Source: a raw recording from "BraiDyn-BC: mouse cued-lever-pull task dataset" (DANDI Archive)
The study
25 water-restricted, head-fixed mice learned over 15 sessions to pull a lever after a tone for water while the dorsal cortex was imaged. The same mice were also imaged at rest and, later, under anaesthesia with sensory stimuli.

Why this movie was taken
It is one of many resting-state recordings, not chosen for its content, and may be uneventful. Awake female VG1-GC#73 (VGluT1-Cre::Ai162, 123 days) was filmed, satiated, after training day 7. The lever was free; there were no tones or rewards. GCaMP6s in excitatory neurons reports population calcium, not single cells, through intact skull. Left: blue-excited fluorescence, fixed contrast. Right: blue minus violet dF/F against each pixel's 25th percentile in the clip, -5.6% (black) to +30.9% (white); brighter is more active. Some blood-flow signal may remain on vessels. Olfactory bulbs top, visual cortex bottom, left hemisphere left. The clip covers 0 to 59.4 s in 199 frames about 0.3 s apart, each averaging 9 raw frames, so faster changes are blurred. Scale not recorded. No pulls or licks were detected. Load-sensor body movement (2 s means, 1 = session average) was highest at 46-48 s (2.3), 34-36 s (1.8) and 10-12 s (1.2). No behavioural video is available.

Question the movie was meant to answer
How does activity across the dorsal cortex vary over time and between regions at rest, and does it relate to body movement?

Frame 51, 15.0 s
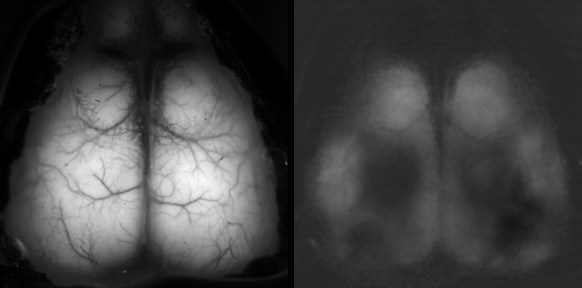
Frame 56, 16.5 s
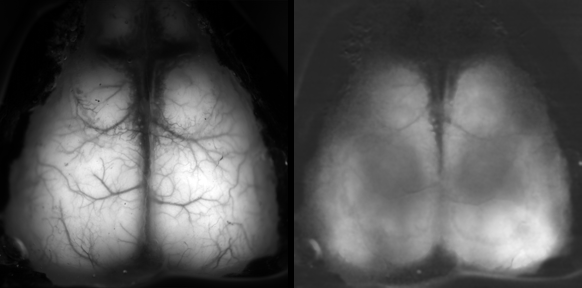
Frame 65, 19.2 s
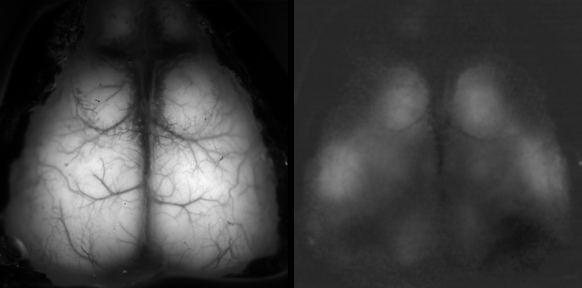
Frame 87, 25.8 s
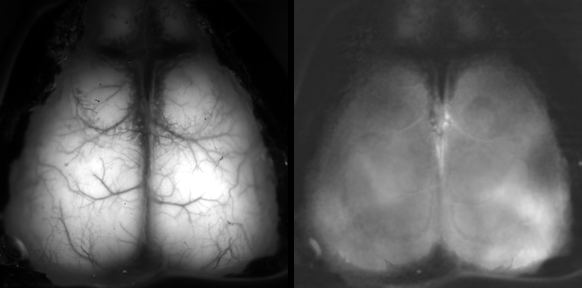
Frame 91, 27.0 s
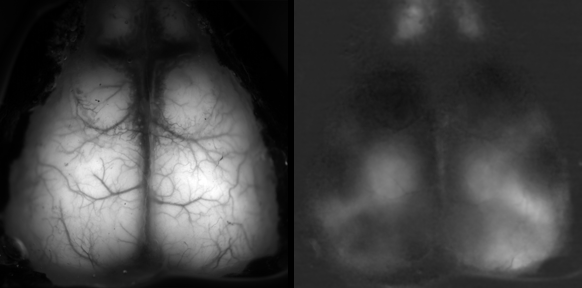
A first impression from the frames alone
Olfactory bulb signal tracks body movement better than any cortical area and outlasts the cortical surge. Seen: the bulbs are bright at 9.9, 23.7, 27.0, 33.9, 35.4, 47.4 and 55.8 s. They are brightest at 35.4 s, after limb cortex has faded and while frontal cortex is at or near baseline. The earlier measurements give r = 0.85 with binned movement and a lag of about 0.3-0.6 s behind limb cortex. Inference: VGluT1-positive mitral and tufted cells may be driven by sniffing that accompanies each movement, or by arousal-related input to the bulb. The later, longer time course could also be blood flow or brain motion under thin bone. No odour was given, so a movement-locked bulb response is not explained by the background.

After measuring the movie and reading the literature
Smell centre brightens when a resting mouse moves
In three of three resting mice given no odour, calcium-sensor light from both olfactory bulbs rose with body movement and trailed limb cortex by 0.2 to 0.5 seconds; the cause, perhaps faster sniffing or arousal, was not tested.

The cause of this signal could not be tested: breathing, pupil, face video and a calcium-independent control are missing, and movement is known only in 2-s bins. What can be said is narrower than the first reader's claim.

The bulb signal is real and movement-coupled in three of three resting mice (zero-lag r 0.83, 0.72, 0.81). In the main movie it holds in both halves of the clip (0.89, 0.85) and in blue light alone (0.84). The coupling is not one-to-one: all 5 strong movement bins contain a raised bulb, yet 4 of 9 bulb events occur with below-average movement. The one task mouse fails at zero lag (0.35-0.38, inside the shift null) and fits only at a 1.5 s delay.

"Better than any cortical area" holds in this movie alone, 1 of 4 awake. In the other two resting mice limb or visual cortex does as well or better (0.75-0.76 against 0.72; 0.87-0.89 against 0.81), and the task mouse is a tie at best lag. Even here the best cortical pixel is close (0.78 against 0.83).

The bulb lags limb cortex in four of four awake movies, by 0.21, 0.26, 0.48 and 1.15 s, with every bootstrap interval above zero; blue alone agrees. In the main movie it falls to half height later in 4 of 4 events, but onset is later in 3, so it is delayed more than prolonged. Slower calcium decay in bulb cells could cause this and was not tested.

Artefacts are unlikely to explain it. In three mice with bright bulbs the implied violet signal is small and opposite in sign. In the main mouse display damping hides violet, and the evidence is only that the bulb matches cortical edge of equal brightness. Rigid shift is small and removing it leaves r 0.82, but axial motion is not excluded and the midline sinus does show artefact. Averaging blurs sniffs but cannot create a relation with an independent sensor. Each clip is one minute per mouse.

Sniffing is the best guess. The nearest paper opened, PMC3610170, shows whole-bulb mitral/tufted fluorescence rising with sniff bursts in clean air, and PMC6893036 shows locomotion raising respiratory rate. Arousal is the main rival: the source paper reports bulb traces closely matching pupil dilation in a task session. What is left as new is the resting movement coupling and short lag behind limb cortex. It is a new case of a known kind, useful mainly as a sniffing or arousal readout. Resting sessions with face video could separate the two.

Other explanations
1. Arousal or neuromodulatory input independent of airflow (about 0.3 as main driver). For: the source paper reports bulb traces closely matching pupil dilation around lever pulls. Not separable from sniffing here.
2. Slower calcium decay in bulb cells or neuropil as the cause of the lag and outlasting, with no later drive (not tested; could explain all 0.2-0.5 s lags). Bulb autocorrelation is broader than limb in 4 of 4 awake movies, as this predicts. The 1.15 s task lag is harder to explain so, but its CI is wide (0.30-1.49).
3. Blood flow or oxygenation (about 0.05). For: bulb arterial oxygen rises with locomotion (PMC6893036). Against: a check in three mice; not directly excluded in the main mouse.
4. Brain motion (about 0.05). For: shift correlates 0.25-0.39 with the bulb; the sagittal sinus brightens up to 50% in blue with events, so vessel or motion artefact does exist in this movie. Against: r 0.82 after shift regression; the bone gap stays within -0.3 to 0.6, although that region is itself damped, and its undamped blue moves by up to 3%. Axial motion not excluded.
5. Scatter from cortex (<0.03). For: six cortical components explain 70% of bulb variance. Against: the bulb is silent at the 16.5 s surge, and the residual still correlates 0.48 with movement.

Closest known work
Nearest: PMC3610170 (opened). Wide-field GCaMP2 in mitral/tufted cells of awake head-fixed mice; sniff bursts raise whole-bulb fluorescence even in clean air, and the authors argue against hemodynamics and movement. Same: odour-free, bulb-wide transients. Differs: sniffing measured; no body movement, no cortex. Left as new: the coupling to body movement at rest and the 0.2-0.5 s lag behind limb cortex, in 3 resting mice.
PMC12307678 (source, opened): OB matches pupil in a task session; not rest, no movement ranking.
PMC6893036 (opened): locomotion raises respiratory rate and bulb oxygenation; no bulb calcium.
PMC8802326 (opened): review; respiration correlates with body movement and arousal.
PMC7378796 (opened by keyword): mitral and tufted cells lock to sniffing without odour.
Abstract only: PMC8007577, mechanosensitive respiratory drive of the bulb; PMC3778317, diagonal-band stimulation raises mitral/tufted firing for 2-35 s.

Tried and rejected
Rejected: 'better than any cortical area' as a general rule (1 of 4 awake movies). Rejected: 'left brighter' as general. Narrowed: 'tracks movement' (4 of 9 main bulb events and 4 of 18 quiet bins go against a tight relation; the task mouse fails at zero lag). Violet recovery in the main mouse failed (damping), replaced by brightness matching and bright-bulb mice. Can processing make it? Averaging 9 frames blurs sniffs and limits lag resolution but cannot create coupling to an independent load sensor; violet subtraction does not make it (blue alone r 0.84, lag 0.58 s); the per-pixel 25th-percentile baseline is a constant offset and scale. Two-dimensional projection mixes bulb layers, so cell type and depth are unresolved. Each clip is 60 s of a 10-min recording, one per mouse, so effect sizes may not hold for whole sessions. Anaesthetised bulbs show 10-15 s drifts of unknown origin, and stimulus responses of at most 0.8 display-%, damped to about a third. Ten searches found no paper ranking bulb against cortex for resting movement; open text only.

